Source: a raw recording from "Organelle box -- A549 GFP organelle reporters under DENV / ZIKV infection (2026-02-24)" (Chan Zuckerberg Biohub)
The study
Live A549 human lung adenocarcinoma cells, each well carrying one GFP-tagged organelle marker, were imaged in 3D every 6 h on a spinning-disk confocal, uninfected (two wells) or infected with dengue or Zika virus.

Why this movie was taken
It is one of 8 dengue fields (well C1) with this marker; 9 Zika fields (D1) and 18 uninfected fields (A1, B1) allow comparison. Nobody chose it for what it shows. Left: GFP-MAP4, a microtubule marker, as a maximum projection that may not span the cells' whole depth; gamma 0.7, fixed contrast, brightest parts can saturate. Right: label-free phase, one plane, reconstructed from brightfield. Scale 0.352 µm per pixel. Four frames, at 0, 6, 12 and 18 h after the first; filming began a few hours after virus was added, exact delay and dose not given. No channel reports which cells are infected. Cells can move, divide or detach unseen between frames. Bleaching, drift and focus are uncorrected. Fields of one well may overlap and are not independent replicates.

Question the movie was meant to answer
In a dengue-virus-treated well, what happens, if anything, to the MAP4 pattern, cell shape and cell number over 18 h, and does it differ from uninfected wells?

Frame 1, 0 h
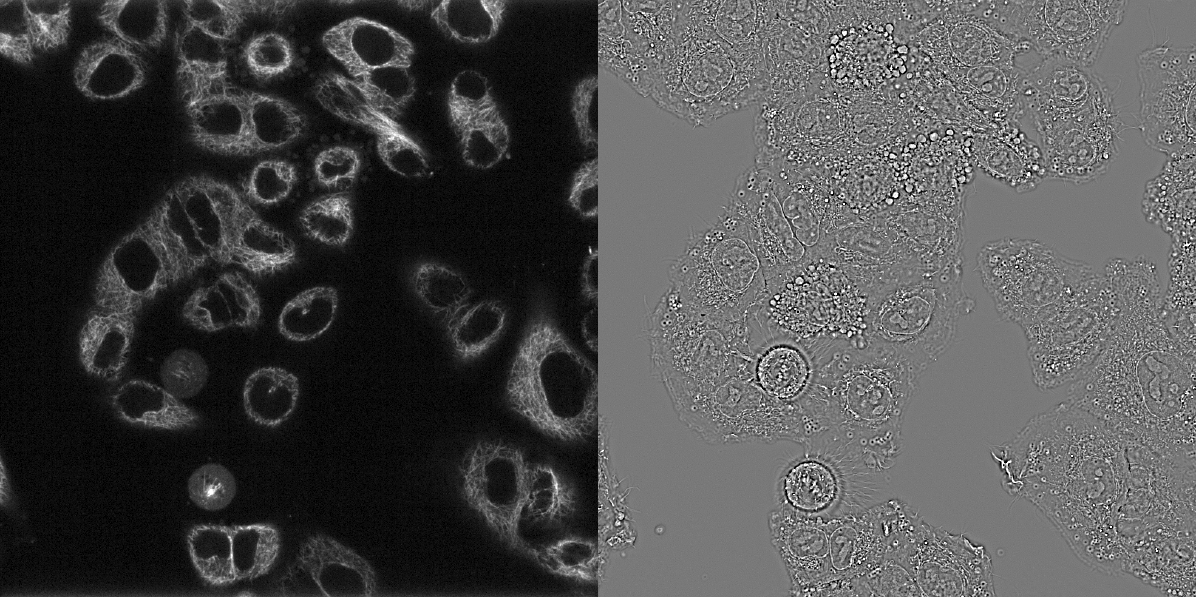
These A549 cells grow as flat epithelial islands. MAP4 binds along microtubules and stabilises them, so GFP-MAP4 reports the tracks that carry organelles, position the nucleus and, in division, form the spindle. From other work, dengue virus enters by endocytosis, its cargo moves partly along microtubules, and it replicates on remodelled ER around the nucleus. The experiment asks whether this disturbs the network, cell shape or survival.

At this point most cells look like working interphase cells: filaments form dense cages around nuclei that exclude MAP4, and a bright spot beside or over the nucleus in two cells is probably the centrosome. Phase shows cytoplasm spreading well beyond many cages. The projection may miss the thin basal layer, so those margins need not lack microtubules.

The population is also cycling. Two rounded cells have lost the interphase array and contain spindle-like MAP4 signal in a diffuse MAP4 background, with retraction fibres still anchoring both to the substrate.

A few cells are already packed with large vesicles. These look optically dense in phase, as nucleoli do, so they are more likely lipid-rich bodies than watery vacuoles; cultured A549 cells are known to store lipid droplets and, after weeks, lamellar bodies [PMC5085087]. Uninfected fields filmed at the same time contain similar cells, so I would not assign them to dengue. This frame is the baseline, though not a strictly pre-infection one.

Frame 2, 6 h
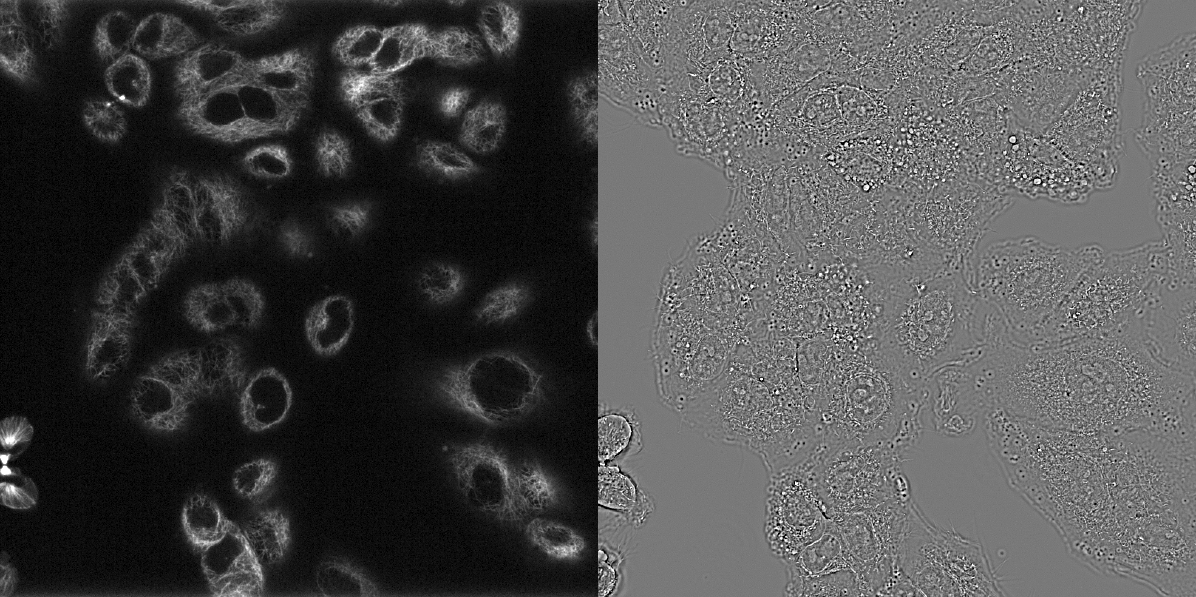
The population keeps dividing and spreading, with no general collapse of microtubules. At the field's edge, one pair of daughters is in late division: dense MAP4 marks the narrow bridge between them, probably compacted central-spindle microtubules, while fresh arrays fan through each still-rounded cell. Higher up, two flattened cells share paired bright MAP4 spots, probably the flanks of a midbody awaiting abscission. Both rounded cells from 0 h are gone, and flat cells with interphase networks occupy or adjoin their places; they probably completed mitosis, though six hours is too long to prove lineage.

The islands have spread toward each other, and cells now cover about three quarters of the field, up from about two thirds, as motile, growing A549 cells would.

Large vesicles are less conspicuous in phase, but the single phase plane sits at a different focus, with doubled cell margins and dark granules where bright ones were common. I therefore cannot say whether the cells lost vesicles.

Several cells now show a hazy MAP4 cap over the nucleus instead of an open cage. Filaments remain visible, so a shifted focal range is likelier than depolymerisation. Nothing here points specifically to dengue.

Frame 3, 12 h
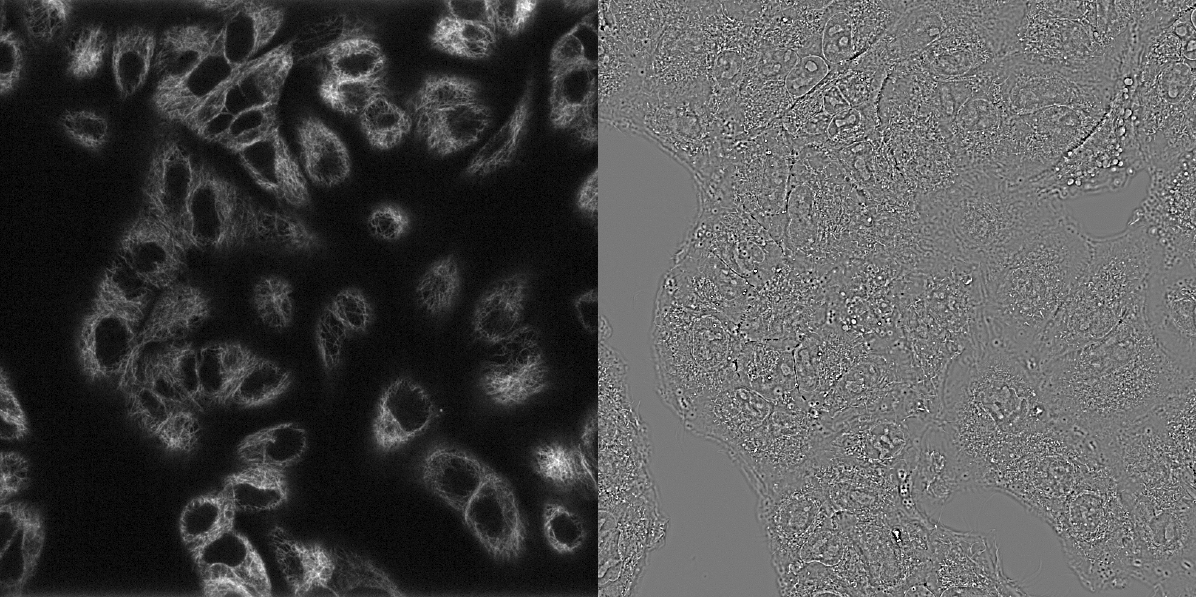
The A549 sheet is knitting itself together while its microtubules stay polymerised. Neighbouring islands have closed much of the gap between them. In the crowded upper part, MAP4 filaments run lengthwise through narrow, tightly packed cells, and phase shows sharper boundaries there. Crowding and junctional tension probably align microtubules with the cells' long axes.

The paired bright MAP4 spots have gone, which would fit completed abscission. Flat interphase cells now occupy the edge where the late-dividing daughters sat, possibly those daughters respread. No clear spindle is visible, but mitosis is brief, so one frame cannot show cell-cycle arrest.

Near the remaining gap, a vesicle-rich cell has become elongated, with parallel MAP4 filaments along its length. It is probably the vesicle-rich cell that bordered this gap at 6 h, stretched between neighbours, so a heavy vesicle load has not cost it its microtubules. Elsewhere, some arrays lie mostly to one side of the nucleus, as one already did at 6 h; ordinary polarity explains this as well as dengue-remodelled ER. I see no widespread cell loss.

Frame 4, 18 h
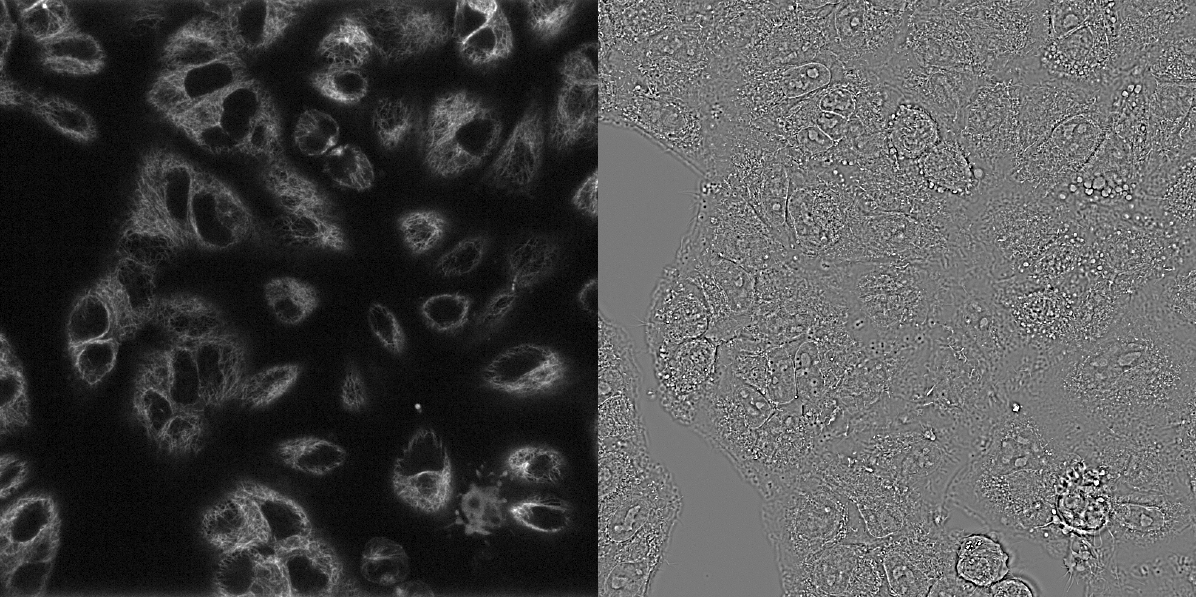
One cell is dying while the rest of the sheet keeps growing. Near the lower gap, its MAP4 has become diffuse, with no resolvable filaments, and MAP4-bearing fragments surround its shrunken, vesicle-filled body. That suggests microtubule breakdown and blebbing, probably apoptosis. Neighbours almost touching it keep crisp arrays, so the loss is confined to this cell. It may be one of the paired cells there at 12 h, but I cannot trace it.

Division continues, arguing against a general cell-cycle arrest: two rounded upper cells carry bright MAP4 foci on either side of their contact, fitting late cytokinesis, and small bright spots between two flatter cells suggest another midbody. A rounded pair at the lower margin, with curved filament bundles and bright MAP4 near their contact, is probably finishing division too. The sheet has meanwhile closed most of the inner gaps.

Dense vesicles are conspicuous again. They ring the dividing upper pair and crowd several interphase cells, while the elongated vesicle-rich cell retains filaments. Vesicle load is therefore compatible with division and an intact network; how far it rose is uncertain because the phase plane's focus varies.

Without an infection marker, one death could be dengue or ordinary turnover. Blebbing cells with diffuse MAP4 fragments also occur in an uninfected field, so this form of death is not specific to virus.

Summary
Microtubules in these A549 cells hold up and organise the cytoplasm around the nucleus, then are rebuilt into a spindle at each division; MAP4 binds and stabilises them. At 0 h most flat cells carried filament cages, two rounded cells contained spindle-like signal, and a few cells were packed with dense vesicles. By 6 h one pair of daughters was in late division at the field's edge, with bright MAP4 in their bridge and fresh arrays fanning through each, and the islands had spread. By 12 h most inner gaps had narrowed and crowded cells carried lengthwise filaments, probably aligned by tension and packing. No division was obvious then, which a single frame can easily miss. By 18 h the sheet was nearly continuous inside, late-division pairs had reappeared, and one cell was breaking up with diffuse MAP4, probably by apoptosis. Its neighbours kept crisp filaments. The population therefore grew, divided and closed up, with no general microtubule collapse.

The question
Partly answered. Interphase filaments persist in all four frames and dividing cells appear at 0, 6 and 18 h. Cells cover about 67% of the field at 0 h and 87% at 18 h, and a rough count by eye of MAP4-bearing profiles rises from about 45 to about 60, so cell number increased rather than fell. Three uninfected fields also spread (55-62% to 78-89%), as did two other dengue fields (68-69% to 85-92%), and all keep filament networks and dividing cells. I see no MAP4 or cell-shape change peculiar to this field. Clear death is limited to one cell at 18 h. The other two dengue fields hold perhaps one to three such cells each at 18 h, while one uninfected field has blebbing cells at 0 and 6 h and the other two show none clearly. These few fields, judged unblinded and not independent within a well, cannot establish a difference in death.

The movie may also end early in infection: in other work perinuclear replication compartments and viral RNA rose from 16 h after infection with Zika virus in HeLa cells [PMC10754076], and A549 cells showed dengue-induced stress signalling at 24 h, still building later [PMC2045667]. Infected cells are unmarked, dose and timing are unknown, and focus and projection depth could hide local perinuclear changes. Absence of collapse is not evidence of absence of infection.

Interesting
1. MAP4 binding may be regulated through mitosis. The rounded cells at 0 h have much diffuse MAP4 and modest spindles, whereas the late-division arrays at 6 h are intensely bright. Release of MAP4 by mitotic phosphorylation, reversed at mitotic exit, could explain this, but so could denser bundles, spindle depth or unequal expression: uninfected cells in mitosis also show diffuse MAP4, yet some have very bright spindles. Low confidence; film single cells minutes apart with a tubulin marker and a phospho-site mutant.

2. Vesicle load and survival may be separable. Dense, probably lipid-rich vesicles fill some cells that keep filaments at 12 and 18 h and ring a dividing pair at 18 h, yet the dying cell is also vesicle-filled. Uninfected fields hold similar cells. Their apparent loss at 6 h coincides with a focus change. Low confidence, because identity is inferred; track cells frequently with lipid-droplet, endosome and viral-protein markers.

3. Some upper cells may be multinucleate. Around 12 h, several unequal MAP4-free spaces lie within what looks like one shared array. Phase shows boundaries between some of them, and uninfected islands contain the same pattern, so tightly packed or overlapping cells are the simpler reading and dengue need not be involved. Low confidence; add DNA and membrane labels.

